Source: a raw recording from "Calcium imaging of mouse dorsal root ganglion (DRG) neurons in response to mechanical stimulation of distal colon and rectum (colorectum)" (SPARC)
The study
The authors record ex vivo DRGs still connected to the colorectum, apply mechanical and chemical stimuli to the colorectum, and map which sensory neurons respond and in which ganglia.

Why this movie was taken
It is one of many recordings across ganglia, mice and stimuli, not chosen for what it shows. It films the L5 DRG of a female mouse (21.7 weeks, zymosan group). VGLUT2 sensory neurons express GCaMP6f (brighter when calcium rises); widefield. The file name indicates mucosal shear, fluid flow along the colorectal lining (20-30 ml/min in the record); onset times are not recorded. Only a small share of the neurons serve the colon. Top: fluorescence as deposited, reduced in size. Bottom: same field, aligned, each spot's rise over baseline relative to its surroundings (black none, white 4%), lightly smoothed in space and time; it hides field-wide changes, and focus shifts, movement or debris can light it up. Rings or crescents there during tissue shifts are probably dust. 175 frames, 0 to 34.8 s, one kept in 12, so brief events can be missed. Scale not recorded; the record's pixel size and frame rate do not fit this file.

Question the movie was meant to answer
Do any neurons in this ganglion change calcium during mucosal shear, and if so where and when?

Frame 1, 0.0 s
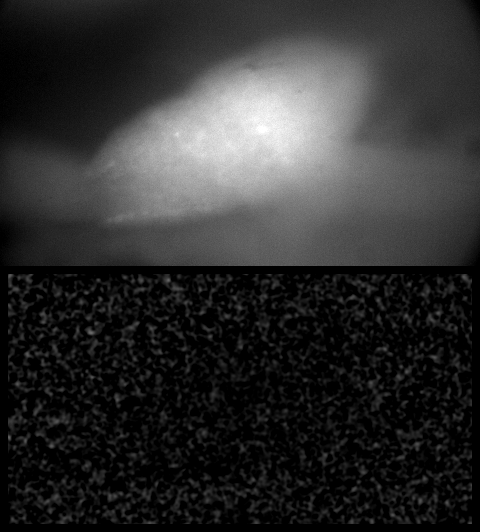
The L5 dorsal root ganglion holds the cell bodies of sensory neurons whose axons run out to the body and, for a small share of them, to the colorectum. Here most glutamatergic (VGLUT2) neurons should carry GCaMP6f, so the whole spindle-shaped ganglion glows, blending neurons at many depths into one haze with only a few distinct bright spots; fainter tissue leaving its ends is probably root and nerve. When fluid shears the mucosa, endings there may open mechanically gated channels and fire. In sensory neurons generally, spikes that reach the soma open voltage-gated calcium channels, and GCaMP6f brightens within a fraction of a second and fades over roughly a second or more after firing stops. The experiment asks which somata receive that message; zymosan, used elsewhere to inflame and sensitise colon afferents, might enlarge the responding group.

At this moment the ganglion appears quiet. The rise-over-baseline map shows only fine speckle, no stronger over the ganglion than outside it, with no compact, soma-sized rise. The brightest spots in the raw image therefore report resting fluorescence, perhaps high GCaMP expression, raised resting calcium or autofluorescence, rather than a new response. Whether shear has begun cannot be told from this frame.

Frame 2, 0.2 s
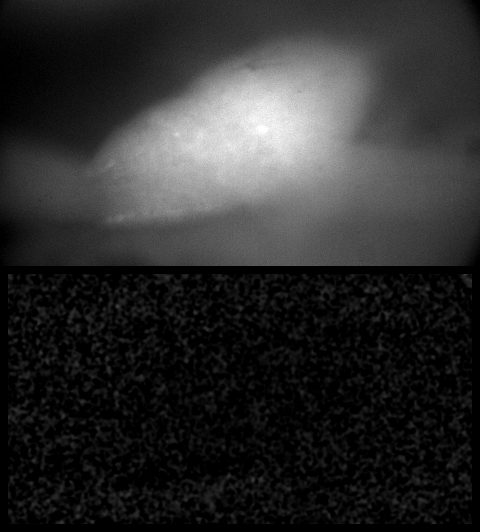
The ganglion stays quiet over these 0.2 s: no soma shows a compact calcium rise, and the speckle in the rise map rearranges at random and grows slightly fainter, as noise does, with no patch persisting from one frame to the next. The same few bright cell bodies or clusters near the middle of the ganglion keep their place and brightness, which supports reading them as resting fluorescence rather than ongoing firing.

The interval is too short to say much more. In other neurons GCaMP6f needs tens to hundreds of milliseconds to brighten after a burst, and a single spike in a large sensory soma may be lost beneath the out-of-focus glow of its neighbours. So the colon afferents are either unstimulated so far, or any firing is too sparse or too deep to show. This stretch probably serves as a resting reference.

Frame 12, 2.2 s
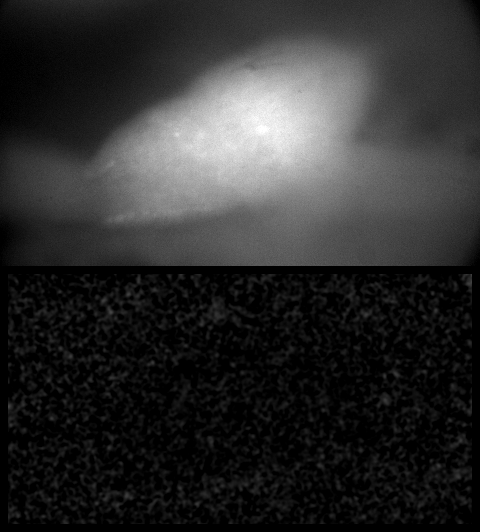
The ganglion's neurons remain at rest through these two seconds: no soma within the ganglion shows a compact calcium rise that builds and then fades as a GCaMP6f transient should. The brightest cell bodies or clusters keep their place and brightness. This longer stretch strengthens the reading that they carry steady resting signal, since a transient lasting about a second should have appeared as a change.

The only hint of local change is a very faint, diffuse patch late in the interval, just beyond the ganglion's upper edge. It is barely above the speckle and lies where no neuronal cell bodies are expected, so drifting debris, slight edge movement or noise is more likely than firing.

Either shear has not begun, or colon afferents in L5 are not yet firing enough to raise somatic calcium detectably. Silence here cannot separate these, nor exclude responses in deep cells blurred by overlying tissue.

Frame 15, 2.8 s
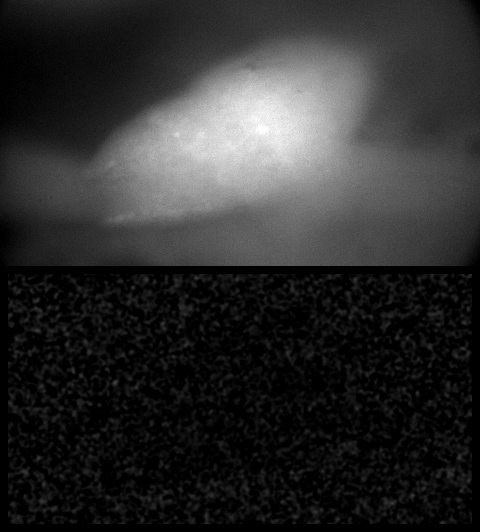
The ganglion's neurons still show no detectable calcium response: over these 0.6 s no soma-sized rise builds and holds in the rise map, and the brightest cell bodies or clusters keep their resting glow. The faint patch just beyond the ganglion's upper edge thins out and is lost in the speckle by 2.8 s. Its fading could suit a calcium signal too, but its position outside the cell-body region and its weakness still favour slight edge movement, drifting material or noise.

A similarly faint streak inside the ganglion, near the smaller bright spot, also disappears. It barely exceeded the flicker and never took on a cell's outline, so it is not evidence of firing.

Any colon afferents here therefore remain either unstimulated or below the level at which their spikes raise somatic calcium visibly through the surrounding haze. With no stimulus time recorded, this silence cannot yet count as a failure to respond to shear.

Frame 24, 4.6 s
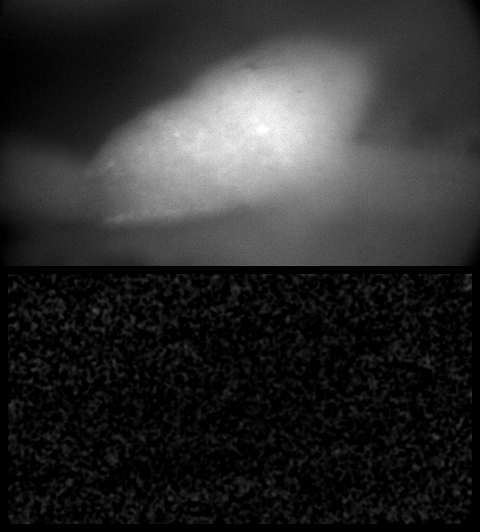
The ganglion's neurons stay at rest through these 1.8 s: no cell body develops a calcium rise that holds its place and outlasts the flicker. The rise map is, if anything, quieter over the ganglion than over the dim tissue around it. This is what photon noise predicts, because the same random fluctuation is a smaller fraction of a bright baseline. The brightest somata or clusters keep their resting glow.

The tissue itself is also still. Its position, its overall brightness and the sharpness of its surface texture hold steady through 4.6 s, so the small differences along the margins are within noise. Nothing yet suggests that fluid is pulling on the colorectum and its attached nerve.

Nearly five seconds without a visible transient argues against strong, sustained spontaneous firing in the superficial neurons. Sparse spikes or activity in deep cells could still be hidden. This stretch therefore looks like an undisturbed resting baseline.

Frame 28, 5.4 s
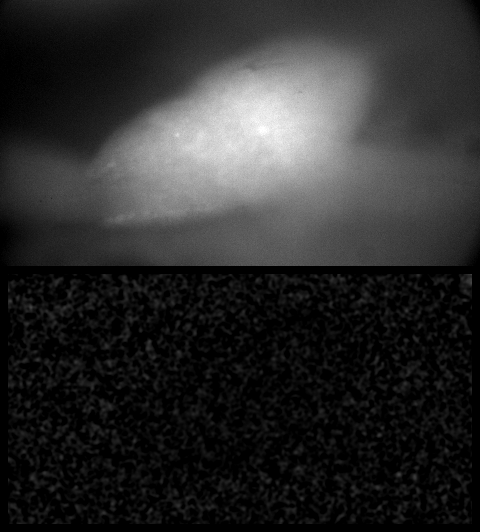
The preparation is disturbed as a unit at about 5.2 to 5.4 s, and the flow has probably just been switched on. The whole ganglion steps sideways by far less than a soma's width, and its fluorescence drops by nearly 2% at the same moment. A change shared by all the tissue cannot be calcium in single neurons; it more likely comes from the attached nerve being tugged and the ganglion moving slightly in the light or focus.

The stimulus reading is an inference, since no onset is recorded. It is supported by other recordings of this ganglion: a second shear run steps at nearly the same time, and distension runs show four plateaus of about 5 s, matching the four 5 s pressure steps used in this preparation (PMC6513768).

The neurons themselves stay quiet. No cell body shows a rise that holds its place, and an elongated fleck near the upper edge at 5.4 s is no stronger than the flicker. If shear has begun, no visible colon afferent has responded within the first 0.2 s.

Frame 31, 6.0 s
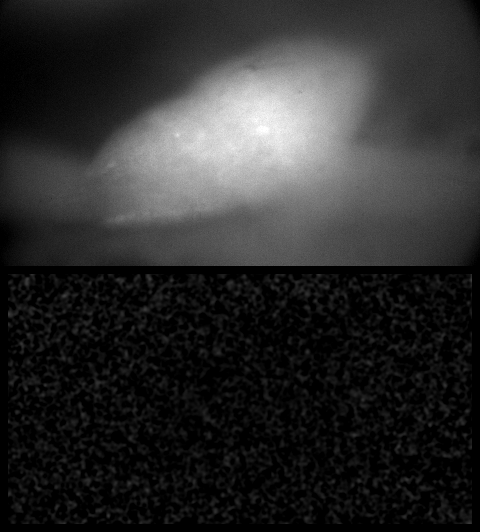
The ganglion's neurons remain at rest through this 0.6 s, although the tissue has just been displaced: no cell body shows a calcium rise that appears in successive frames, and the speckle stays weakest over the ganglion itself. The elongated fleck near the upper edge fades into the flicker by 6.0 s without taking on a soma's outline, so discounting it still seems right.

The ganglion stays in its new position and at its lower brightness instead of springing back. A held offset suits a sustained pull, as continuous flow through the colorectum would give, better than a passing jolt of the bath. The bright resting bodies and the beaded lower margin keep their sharpness, and the displacement by itself lights up no spot in the rise map.

If flow began near 5.2 s, colon afferents have been silent or below detection for its first 0.8 s. Wetting or filling of the lumen, slow build-up of shear, or too few spikes to lift somatic calcium above the haze could all explain a delay.

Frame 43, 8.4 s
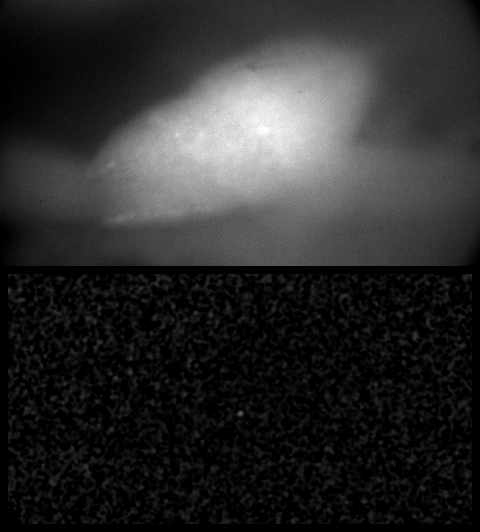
One neuron near the centre of the ganglion begins to raise its calcium. The rise map shows a compact spot beside the larger bright cell body or cluster, toward the lower margin; it is at the edge of detection at 8.0 s and clearly above the speckle by 8.4 s, where the local rise is about 2%. This is the first event in the recording that resembles a response from a single cell.

Spikes have probably reached this soma and opened voltage-gated calcium channels, and a signal climbing over a few tenths of a second suits GCaMP6f. The ganglion's position and focus do not change at this moment. Its displacement came about 3 s earlier and left this place dark, so movement is a poor explanation.

The timing fits a colon afferent recruited about 3 s into the flow, if that displacement marks its onset, but a spontaneous discharge could start at the same time. The spot is compact, so it may be a small neuron or the in-focus part of one. The other neurons stay quiet.

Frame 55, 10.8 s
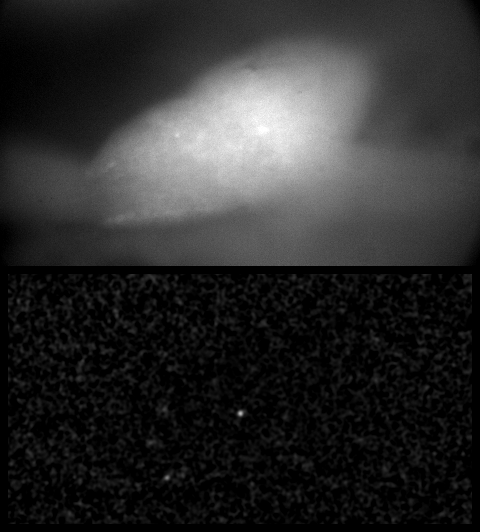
The neuron near the centre of the ganglion keeps its calcium raised: its spot strengthens until about 9.4 s, when the local rise is near 5%, then holds through 10.8 s. In DRG somata GCaMP6f usually returns to baseline within 1 to 2 s, and its transients sum when spikes come faster than about one every 2 s (PMC6513768). A plateau therefore suggests repeated spikes that keep bringing calcium in. A focus or position change does not explain it, because the ganglion stays still and equally sharp.

A second cell follows near the lower margin, starting at about 9.2 s and reaching a rise of roughly 3% by 10.8 s. Its later onset on motionless tissue favours a separate neuron over a moving bead.

Two much weaker patches join them. One between the smaller bright body and the lower margin lifts slightly from about 8.6 s, and another beside the smaller bright body appears near 10.4 s. At about 1 to 2% they are only candidates. Staggered onsets would suit afferents with different thresholds or positions along the colorectum, although spontaneous firing could look the same.

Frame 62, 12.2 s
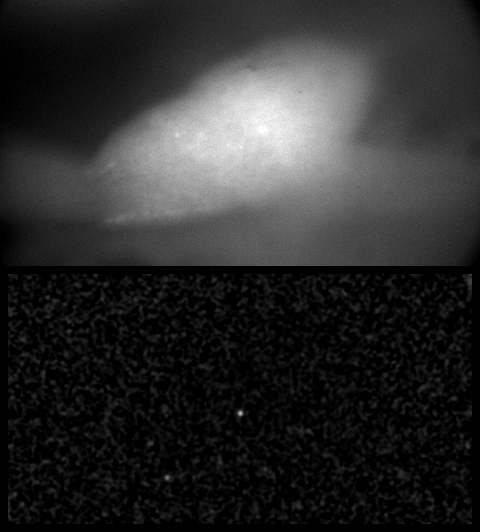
Two cell bodies now hold raised calcium together. The central neuron's spot stays in place at nearly constant strength through 12.2 s, almost four seconds after it appeared, and a small bright point is now just visible there in the raw image. The cell near the lower margin also persists in every frame and becomes rounder. The beaded edge beside it does not move or sharpen, so a movement explanation has little support.

Neither cell shows the decay expected after a single brief burst, so each is probably still firing, with calcium entry balancing pumping and buffering. Slowly adapting mechanosensitive afferents could do this under continuous flow, but so could ongoing spontaneous discharge.

The two fainter patches, one beside the smaller bright body and one between it and the lower margin, flicker in and out of the speckle frame by frame. Averaged over these seconds, however, both stay raised by about 1 to 2%, so they are probably weak or deep responders seen through haze. The rest of the visible ganglion stays quiet, which fits a small share of colon afferents without proving that these cells serve the colon.

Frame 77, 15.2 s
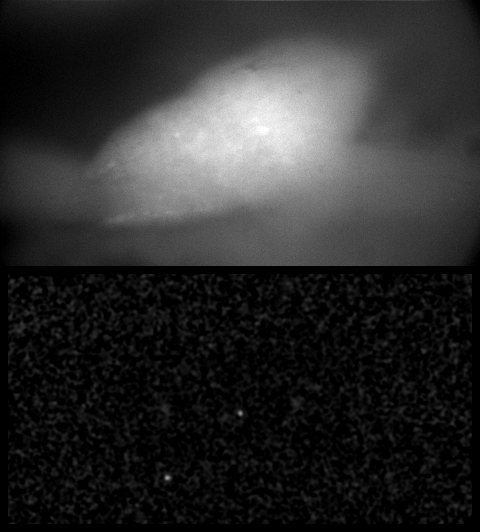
The two cells now diverge: calcium at the lower margin keeps climbing while the central neuron's declines. The marginal signal rises to a peak near 14 s and holds, ending stronger than the central one, and a brighter bead is visible there in the raw image. A slow build over several seconds suggests calcium entering with repeated spikes faster than it is cleared. The central cell loses about a third of its rise, as adapting discharge would produce. Opposite trends on still tissue point to two independently firing cells.

The weak patch between the smaller bright body and the lower margin stays raised until about 14.8 s and then falls by nearly half. The patch beside the smaller bright body stays slightly raised. A further faint patch, on the far side of the larger bright body toward the upper edge, lifts by about 1% from roughly 13.6 s. All three are close to the limit of detection.

At 15.2 s a new diffuse glow begins on the far side of the larger bright body. The tissue does not shift or change sharpness then, so it may be another neuron starting to respond.

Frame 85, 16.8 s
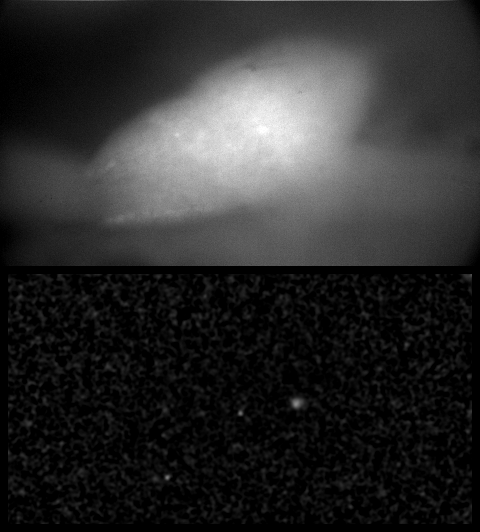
A third neuron, on the far side of the larger bright body from the central cell, now raises its calcium and becomes the strongest signal in the ganglion at this moment. Its rise starts as a faint patch near 15.0 to 15.2 s, builds until about 16.2 s and then roughly holds, at a level in the map similar to the central cell's earlier peak. A climb over about a second suggests a train of spikes loading the soma with calcium rather than one spike. The signal is about twice as wide as the two earlier spots, so this neuron is probably larger, or lies deeper and is blurred.

Both earlier cells weaken but persist. Their firing may be adapting, with calcium cleared faster than it enters; the ganglion's position and sharpness do not change, so a focus shift is unlikely to be the reason.

This recruitment comes about 10 s after the tissue displacement that probably marks flow onset. So long a delay makes a direct response to the start of shear less likely, but a late response or spontaneous firing both remain possible.

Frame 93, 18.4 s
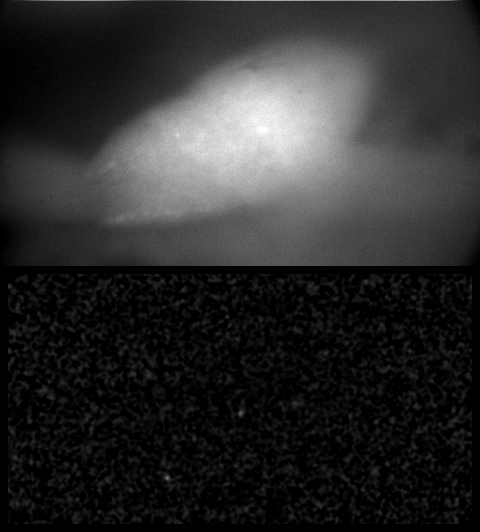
The third neuron has stopped firing, or nearly so, and is clearing its calcium. Its rise holds until about 17.2 s, falls through 17.4 to 18.0 s, and is barely above the speckle by 18.4 s. The event has lasted a little over three seconds, with a climb over about a second and a smooth fall over a similar time. This suits GCaMP6f after a short spike train, as pumps and buffers remove calcium.

The burst is a property of this cell. In a second shear recording of the same ganglion the same position shows a similar burst near 9.4 to 13 s, and in a distension recording another near 17 to 19 s that begins just before a pressure step ends. A stereotyped discharge that wanders relative to the stimulus makes spontaneous bursting more likely than a rapidly adapting response to shear.

The central and marginal cells persist at similar strength, the central one now for ten seconds. Their persistence on still tissue keeps sustained firing the best reading, although their compact outlines leave open whether a whole soma is in focus.

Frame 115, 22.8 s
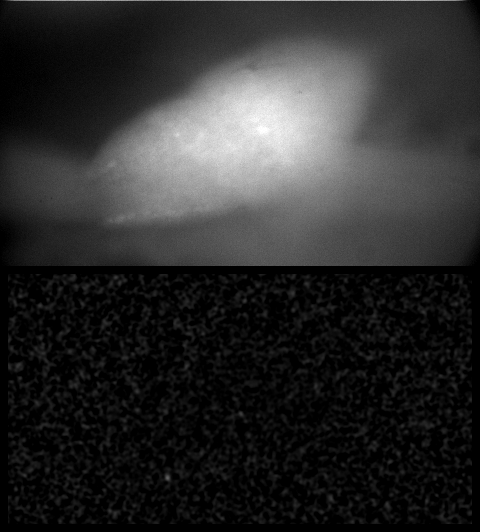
The third neuron stays at rest after its discharge: a faint remnant is gone by about 19.6 s and no second rise appears at its position through 22.8 s. The event looks like one short burst rather than the start of continuous or rhythmic firing.

The central and marginal cells keep their calcium raised but let it fluctuate independently. The central cell strengthens briefly near 21.6 s and then falls to about half of that by 22.8 s, still above the speckle. The marginal cell weakens from about 20.4 s, with dips near 21.2 and 22.4 s, and recovers partly at 22.8 s as the central one drops. The ganglion's position and sharpness are steady throughout, and the two cells do not rise and fall together, so a focus shift does not account for these changes. Irregular spiking, with calcium cleared during pauses, would.

The overall slow decline in both cells is what adapting afferents would show under a steady stimulus. A faint patch outside the ganglion at 20.6 s does not last, and no new neuron is clearly recruited.

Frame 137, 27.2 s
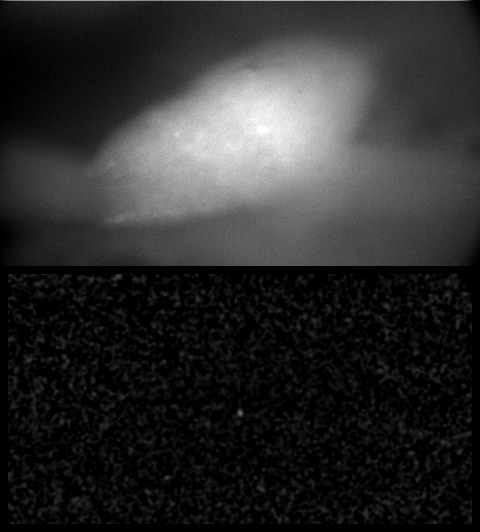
The two sustained cells keep firing irregularly until the end of this interval, when the tissue springs back. The central cell recovers by about 24 s, dips near 25.4 s and is clear again through 27.2 s. Short pauses in spiking, each letting calcium clear before the next spikes restore it, could produce this. The marginal cell holds to about 25.2 s and then weakens, though some rise is left. The three weak patches also remain slightly raised on average.

At 27.2 s the whole ganglion moves back close to its first position and its fluorescence recovers by about 1.4%, reversing the step at 5.2 to 5.4 s. This probably marks the end of flow, about 22 s after its start; a second shear recording of this ganglion shows the same return at nearly the same time. Between the two steps position and sharpness held steady, so the cells' dips are not movement.

The third neuron shows no second burst, and no new neuron is recruited. About eight seconds of silence after its discharge, with flow probably still running, argues against continuous drive to that cell.

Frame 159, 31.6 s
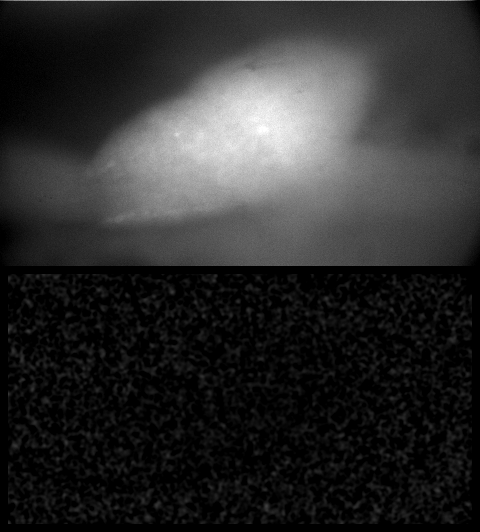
The active cells return to rest together as soon as the tissue springs back. The central cell's calcium starts to fall at about 27.4 s, drops to roughly half by 27.6 s and reaches baseline near 28.6 s; the marginal cell's smaller remaining rise fades over the same second. The weak patches sink toward baseline too. No soma-sized rise replaces them through 31.6 s, and the third neuron stays silent.

A fall over about a second suits GCaMP6f after spiking stops, since DRG somata usually recover within 1 to 2 s (PMC6513768). The return movement itself is unlikely to have erased these signals: the equal and opposite step at 5.2 s changed brightness at these two places by only about 0.1 to 0.2%, against the 2 to 3% lost now.

The simplest reading is that flow ended at about 27.2 s and removed a shared drive from afferents that had been firing through it. This strengthens a link between the sustained cells and shear, although the stimulus times are inferred from the tissue's movement rather than recorded.

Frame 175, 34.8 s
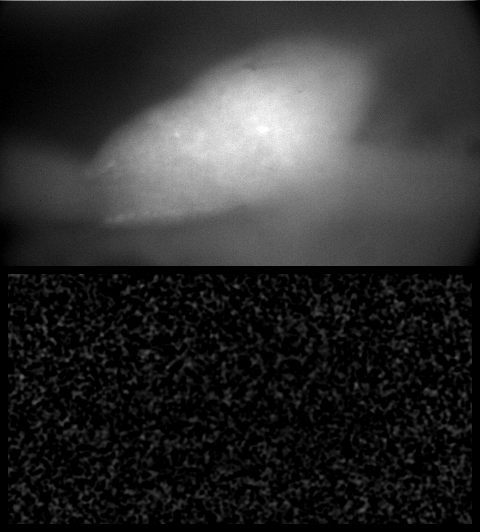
The ganglion's neurons end the recording at rest: through 34.8 s no soma-sized rise builds and holds, and neither the two sustained cells nor the third neuron becomes active again. The stronger speckle at 34.8 s covers the ganglion and the tissue outside it alike, so it is noise, probably because smoothing in time has fewer frames to average at the end of the file. The tissue holds its resting position.

Over the whole movie, two compact cells, central and marginal, raised their calcium about 3 and 4 s after the tissue was displaced at 5.2 s, and lost it within about a second and a half of its return at 27.2 s. Sustained activity confined to the probable flow period makes them the best candidates for shear-driven colon afferents. In a distension recording that shares this one's layer label and view, neither place lights up despite larger tissue displacement, which suggests mucosal-type afferents and argues against movement.

The third neuron's burst, from about 15 to 19 s, is equally real, but similar bursts at other times in other recordings make spontaneous discharge likelier.

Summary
The L5 ganglion holds the cell bodies of sensory neurons, a small share of which serve the colorectum. When their endings fire, spikes that reach the soma can open voltage-gated calcium channels, and GCaMP6f then brightens until pumps and buffers clear the calcium, usually within 1 to 2 s in DRG somata (PMC6513768).

The ganglion showed no calcium rise for the first 8 s. At about 5.2 to 5.4 s the whole ganglion shifted by far less than a soma's width and dimmed by nearly 2%; it held that state and sprang back at 27.2 s. This probably marks the flow, about 22 s long. A compact central cell raised its calcium from about 8.0 s, reached nearly 5% by 9.4 s and declined slowly; a second cell near the lower margin started at about 9.2 s and peaked near 14 s. Both fluctuated independently, stayed raised to 27.2 s and were back at rest by about 28.6 s. Two or three fainter patches, of about 1 to 2%, were raised on average during the same period. A third, broader neuron beside the larger bright body fired one burst, from about 15.0 s, peaking between 16 and 17 s and nearly cleared by 18.4 s. The rest of the visible ganglion stayed quiet.

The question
Yes, at least three neurons very probably changed calcium. The central cell (8.0 to about 28 s) and the lower-margin cell (9.2 to about 28 s) are clear at 10.8 and 18.4 s. They began about 3 and 4 s after the displacement that probably marks flow onset and ended within about 1.5 s of its reversal. The third, on the far side of the larger bright body from the central cell, was active from 15.0 to about 19 s, with its fall from 17.2 to 18.4 s. The frames at 0.0, 4.6 and 34.8 s show no response. The first two are probably shear-driven; the third probably is not. Flow times are inferred from tissue movement, not recorded, so cause is not proven, and deep or sparse firing could be missed.

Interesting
1. The two sustained cells behave like slowly adapting mucosal afferents. Neither place lit up in a distension recording at the same layer label, although the tissue moved more there, so movement is a poor explanation. In an earlier study of this preparation the few L5 colorectal afferents all responded only to strong distension (PMC6513768), so shear-responding L5 cells would be unusual; zymosan might have recruited them, which is a guess. I am fairly sure they are active cells and moderately sure of the shear link. Repeated flow with logged onsets, saline-group L5 ganglia and retrograde labelling from the colon would test it.

2. The third neuron's burst recurs. The same place fires a similar burst at 9.4 to 13 s in another shear run and at about 17 to 19 s in a distension run, starting before a pressure step ended. Spontaneous bursting is likelier than a rapidly adapting response. I am sure of the transient and fairly confident of this reading. Long recordings without flow, and conduction block in the colonic nerve, would separate ganglionic from peripheral origin.

3. The central and marginal cells responded with delays of about 3 and 4 s. Slow build-up of shear, filling of the lumen or slow summation of sparse spikes could explain it. My confidence in any one is low. Pressure and flow sensors in the colorectum, with nerve recording alongside imaging, would show when the endings first fire.

